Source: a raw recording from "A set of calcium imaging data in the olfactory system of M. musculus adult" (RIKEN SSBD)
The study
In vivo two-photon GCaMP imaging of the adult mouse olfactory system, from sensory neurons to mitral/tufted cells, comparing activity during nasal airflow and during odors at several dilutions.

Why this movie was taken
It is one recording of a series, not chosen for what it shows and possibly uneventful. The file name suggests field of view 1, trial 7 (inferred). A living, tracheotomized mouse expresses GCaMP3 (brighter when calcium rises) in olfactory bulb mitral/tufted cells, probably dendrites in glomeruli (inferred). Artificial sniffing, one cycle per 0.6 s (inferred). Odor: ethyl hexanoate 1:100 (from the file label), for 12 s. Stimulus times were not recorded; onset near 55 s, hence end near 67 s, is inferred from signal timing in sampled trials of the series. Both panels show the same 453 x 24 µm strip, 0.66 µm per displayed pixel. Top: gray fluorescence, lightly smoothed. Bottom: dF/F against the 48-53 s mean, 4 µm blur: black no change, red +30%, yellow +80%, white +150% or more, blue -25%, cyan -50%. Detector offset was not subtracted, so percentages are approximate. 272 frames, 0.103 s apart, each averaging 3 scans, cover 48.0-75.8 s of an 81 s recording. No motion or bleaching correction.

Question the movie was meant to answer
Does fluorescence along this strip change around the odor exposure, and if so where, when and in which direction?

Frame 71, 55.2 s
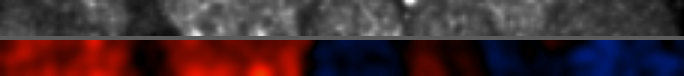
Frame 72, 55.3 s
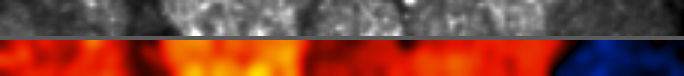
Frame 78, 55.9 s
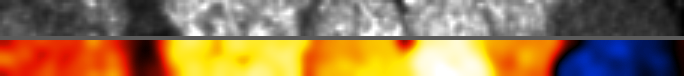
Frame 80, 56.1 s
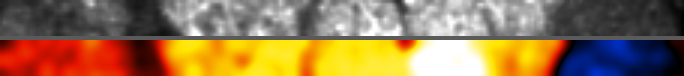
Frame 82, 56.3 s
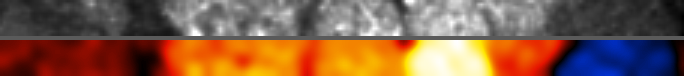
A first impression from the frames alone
One glomerulus goes from early excitation to suppression below baseline, then to a growing rebound after the odor. Seen: mitral/tufted tufts reach about +90% by 55.9 s, lose most of the response by 58.3 s, sit below their mean from about 59.9 s to 70 s, then rise over successive sniffs to about +45% by 75 s. The first glomerulus keeps pulsing until about 67 s, so general bleaching or failed odor delivery explains this poorly. Known: adaptation limited to the odor response would return the tufts to baseline, not below it. Inference: the best-matched sensory axons may enter depolarization block at high concentration and fire again as odor thins. Lateral inhibition followed by rebound is the main rival, but recovery starts about 3 s after the neighbours' responses collapse, so simple release from their drive fits poorly. The rebound could therefore be a delayed readout of residual odor by sensitive receptors.

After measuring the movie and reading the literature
A glomerulus falls silent mid-odor, then overshoots afterwards
During a 12-second strong odor, one smell-processing unit in the mouse brain fired strongly for about two seconds, then went quiet for about eleven, and about three seconds after the odor ended it began to climb well above its starting level, in all four trials examined.

A glomerulus is where sensory axons of one receptor type meet the dendrites of a few output neurons. This strip shows six calcium domains, taken as glomeruli; the finding concerns one, G2, in four trials at one odor strength, probably from one animal.

Three things are untested: whether sensory axons fall silent, whether the effect depends on concentration, and when odor leaves the nose. The first reader's mechanism, presynaptic block followed by readout of residual odor, therefore stays an inference.

The observation is real in 4 of 4 trials. In the main one G2 rises to a sniff-averaged +108%, halves by 57.5 s, lies near -19% until 70 s and climbs to about +49% by 75 s. Drift is under one pixel and G2's pattern at rebound matches baseline. Averaging three scans cannot create this slow sequence.

During suppression G2 is nearly disconnected from the sniff cycle: its rhythm falls from 14-18% before odor to 4-7% late in odor and 0.6-2.3% just after it, 4 of 4. This is more than a return to rest. But G3-G5 also sink below baseline once the odor ends, so post-odor silence is shared.

Simple release from lateral inhibition fits poorly. G6, suppressed throughout odor, recovers within 0.6 s of the first glomerulus falling; G2 starts 2.9-3.5 s after it, 4 of 4. One comparison glomerulus cannot exclude slow inhibition confined to G2. Loss of sensory drive is the better reading, at about 60%, supported by glutamate imaging in which suppressed output cells nearly always had reduced input (PMC8059884).

The rebound's cause is open. I first read its phase as almost pure airflow rhythm. A clock check reversed that: the fitted period was too short, and with drift-corrected periods the rebound lies 48-80 ms before the airflow phase, against 130-147 ms for early odor. It is intermediate. Only its direction is firm: the phase moves toward airflow as the response grows, for every period tried, 4 of 4. G1 also stays +7 to +13% at the end, which leftover odor or slow recovery could explain. Residual odor (about 40%), enlarged airflow drive (30%) and a bulbar overshoot (30%) all remain.

The nearest opened paper, PMC8059884, reports adapting and suppressive input during odors of 2-4 s. What remains new is the whole sequence, with the delayed overshoot, within one long trial. Lecoq 2009, cited for collapse at high concentration, could not be opened, nor could the probable source paper be found, so novelty is provisional. Decisive tests are the dilution series, axon imaging, an odor sensor, and stopping airflow after the odor.

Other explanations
Suppression.
1. Lateral inhibition (about 20%). For: G3-G5 are active throughout. Against: neighbours decline smoothly while G2 shuts off, and G6 recovers within 0.6 s while G2 waits about 3 s, 4 of 4. That is one comparison glomerulus; slow inhibition confined to G2 is not excluded.
2. Depolarization block of the mitral/tufted cells themselves (about 10%). Against: expected to leave calcium high (established knowledge), and it falls below baseline.
3. Other bulbar causes, such as presynaptic or feedback inhibition (about 8%). Untested.
4. Motion, focus, bleaching, splicing or display (under 2%).
Rebound.
5. Residual odor with recovering input (about 40%). For: with a drift-corrected clock (period 0.5997-0.6002 s) the rhythm at 74-75.8 s is still 48-80 ms earlier than baseline airflow, against 130-147 ms earlier in early odor, so it is intermediate; G1 is still +7 to +13% at 74-75.8 s, 4 of 4; G2 responds one frame before G3, 4 of 4, and before G5 in 3 of 4, compatible with high sensitivity. Against: phase moves toward airflow while the response grows; a G1 tail may also be slow recovery.
6. Enlarged airflow-locked drive (about 30%). For: rhythm about twice its baseline size, 4 of 4. Against: the intermediate phase in the drift-corrected clock.
7. Post-inhibitory overshoot or gain change in the bulb (about 30%). Compatible with the slow growth; untested.

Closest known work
Nearest opened: PMC8059884, Moran 2021 (opened). Same: adapting and suppressive glutamate input to mitral/tufted cells, more adaptation at high concentration, suppression nearly always shared by glutamate; OSN adaptation named as a possible cause. Differs: 2-4 s odors; the passages read describe no late rebound. Left as new: excitation, loss of rhythm, and delayed above-baseline rebound in one glomerulus within one long odor trial.
Lecoq, Tiret and Charpak 2009 (PMC6666444): tried, not in the open collection. PMC4585128 says that it used field potentials in anesthetized rats and found fast, peripherally mediated adaptation at high concentration. Same: collapse during strong odor. Whether it shows undershoot or rebound is unknown, so novelty is provisional.
PMC4585128 (opened): 30 s odor lowers later glomerular responses for minutes, attributed to sensory neurons. Differs: reduced, not overshooting.
PMC11908152 (opened): non-monotonic mitral/tufted glomeruli, attributed to inhibition and stated not to be rapid adaptation.
PMC3578271 (opened): OFF responses in juxtaglomerular neurons. Differs: other cell type, transient at offset.
PMC9925048 (opened): locust receptor neurons with separate excitatory, delayed, offset and inhibitory motifs.
PMC5719977 (opened): continuous odor backgrounds in GCaMP3 mitral cells; no relevant passage on offset or rebound returned.
PMC5890244 (opened): first-sniff analysis, not informative here.
PMC9352350 (opened): only a reference list matched.

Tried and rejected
My phase argument: with a period fitted over the whole movie (about 0.5987 s) the rebound looked like 1.8-2.3 times baseline plus 0.05-0.15 times odor. A check shows the rhythm drifting later, mostly 1-6 ms/s before and during odor, so that period is too short. At 0.5997-0.6002 s the odor part is 0.57-1.39 of the airflow part; the decomposition is not usable. Post-odor drift estimates are inconsistent (-6.7 to +7.4 ms/s). Measured relative to G3, G5 and G6 instead, the rebound is about 20-50 ms earlier than baseline, still intermediate, if those glomeruli keep their phase.
Focus, motion, saturation, repeated frames: rejected. G2 following its neighbours: rejected. One sub-part causing the effect: rejected, though columns 180-215 fall more (-27%) than 215-295 (-15%) in trial 7.
Against uniqueness: G3-G5 also fall 24-46% below baseline after odor, and G3 loses nearly all its rhythm, so post-odor silence is shared; the collapse during odor with later overshoot is seen only in G2, 1 of 5 odor-excited or 6 domains in this strip.
Against consistency: suppression is weaker and recovery earlier in trials 9 and 10 (baseline recrossed at 70.7 and 71.1 s, against 71.6 and 71.8 s in trials 7 and 6). Early-response and rebound column maps do not agree reliably (r 0.06-0.69).
The dark gap left of G2 brightens to +25-53% at 58.5-60 s without clear rhythm; source unidentified. Another trial could not be opened; searches ran out.

